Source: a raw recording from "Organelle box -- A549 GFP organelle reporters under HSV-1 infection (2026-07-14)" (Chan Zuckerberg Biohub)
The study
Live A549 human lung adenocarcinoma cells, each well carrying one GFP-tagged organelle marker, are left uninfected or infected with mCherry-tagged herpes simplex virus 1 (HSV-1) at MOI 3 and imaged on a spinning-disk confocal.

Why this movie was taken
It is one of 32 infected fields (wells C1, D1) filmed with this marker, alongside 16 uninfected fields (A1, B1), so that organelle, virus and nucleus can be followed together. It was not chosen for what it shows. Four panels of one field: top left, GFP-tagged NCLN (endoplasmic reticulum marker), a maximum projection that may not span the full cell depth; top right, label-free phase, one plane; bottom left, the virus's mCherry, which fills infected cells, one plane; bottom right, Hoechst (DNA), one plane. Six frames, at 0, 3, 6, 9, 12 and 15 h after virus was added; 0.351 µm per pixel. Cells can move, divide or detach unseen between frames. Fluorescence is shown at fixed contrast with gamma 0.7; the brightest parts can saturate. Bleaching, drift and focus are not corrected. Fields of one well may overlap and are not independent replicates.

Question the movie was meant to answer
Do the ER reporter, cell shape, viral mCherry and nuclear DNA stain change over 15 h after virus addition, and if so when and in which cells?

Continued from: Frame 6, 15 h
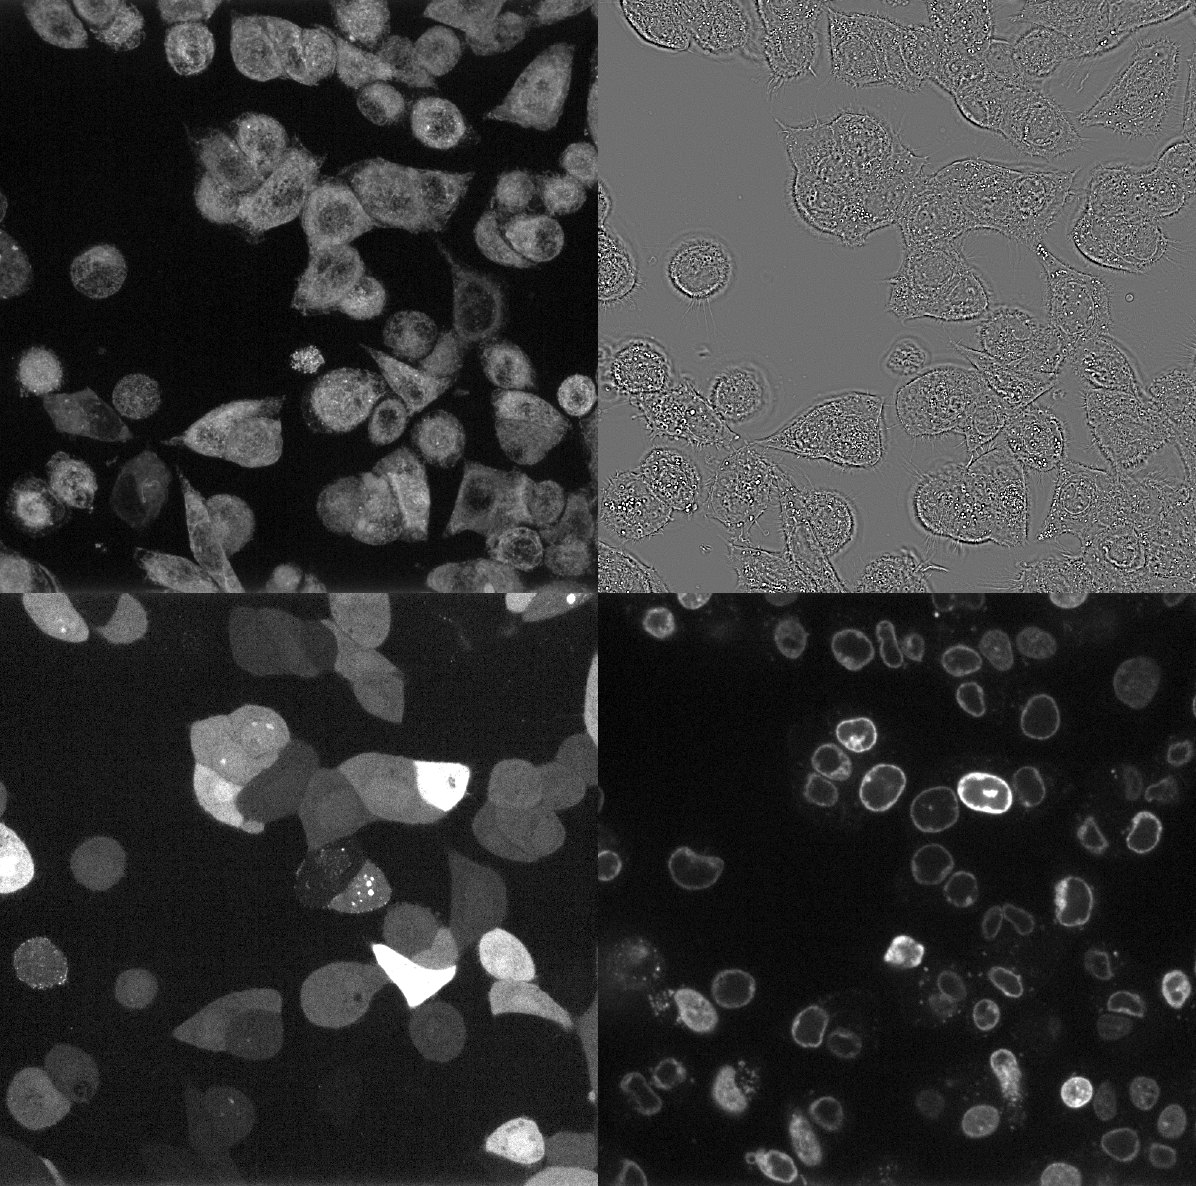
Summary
HSV-1 uses the host nucleus to express and copy its genome and, from other work, makes its glycoproteins on the ER. At 0 h the A549 cells formed a spread sheet with NCLN filling the cytoplasm, DNA-filled nuclei and no mCherry above background. By 3 h some cells had retracted and rounded, and two or three were just above mCherry background, one with a rim-stained nucleus. At 6 h about ten cells expressed mCherry, and about half of these had hollow nuclei, probably because viral replication compartments displaced host chromatin. Somewhat over twenty cells were positive at 9 h and forty or more at 12 h; by 15 h most positives had brightened, with fewer than ten added. This staggered onset fits differing dose or host state after primary infection, but spread cannot be excluded. The sheet broke into separate and clustered cells, though some rounded cells respread at 12 h. One cell pair apparently completed division between 6 and 9 h, and both daughters were weakly positive at 15 h. Most cells remained attached at 15 h.

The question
Largely answered. mCherry rises: absent at 0 h, a trace in two or three cells at 3 h, in about ten at 6 h and in most by 12–15 h; three uninfected fields stay dark. Rim-stained nuclei go from none of 54 at 0 h to one at 3 h, five at 6 h, 12 at 9 h, 22 at 12 h and 28 of 53 at 15 h, nearly all in positive cells; uninfected fields show none. Median nuclear DNA stain falls by more than half, against about a quarter to a third in uninfected fields, though focus and bleaching contribute. Cells shrink back from 74% to 41% of the field, whereas uninfected fields fill in, so the retraction goes with infection although it does not follow mCherry cell by cell. NCLN mainly follows shape; two cells became mesh-like at 9 h, one barely positive then, and both were clearly positive by 15 h. NCLN within cells dims by about 39%, against 20–25% in uninfected fields, so bleaching explains only part; positive cells are no dimmer than negative ones here.

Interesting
1. Some cells round before mCherry appears, and some later respread while positive. Uninfected fields show no such wave, so an early viral effect on cytoskeleton or adhesion is likely, though a reaction to the inoculum is not excluded. The sequence is fairly certain, the mechanism is not. Compare mock inoculum and UV-inactivated virus with frequent imaging and an actin marker.

2. Chromatin displacement is not proportional to mCherry. The brightest-staining nucleus cleared to a rim and island between 6 and 12 h as its cell went from background to moderate mCherry, and one rounded cell had a rim-only nucleus from 9 h yet stayed at mCherry background to 15 h. Reporter output and replication may be uncoupled, or some of the virus may lack a working reporter. I am moderately sure, as DNA is seen in one plane. Track ICP8 with mCherry in z-stacks, with and without a viral polymerase inhibitor.

3. The two NCLN-dim cells beside the gap and the puncta-rich cell stay mCherry-dark at 15 h, with largely DNA-filled nuclei and Hoechst-positive specks nearby. Stress or DNA sensing might restrict infection, or this may be chance. Low NCLN alone is unlikely to protect, since other dim cells turned positive. Confidence is low with three cells. Score many fields blind, identify the specks with mitochondrial, lysosomal and mycoplasma stains, and test STING loss.

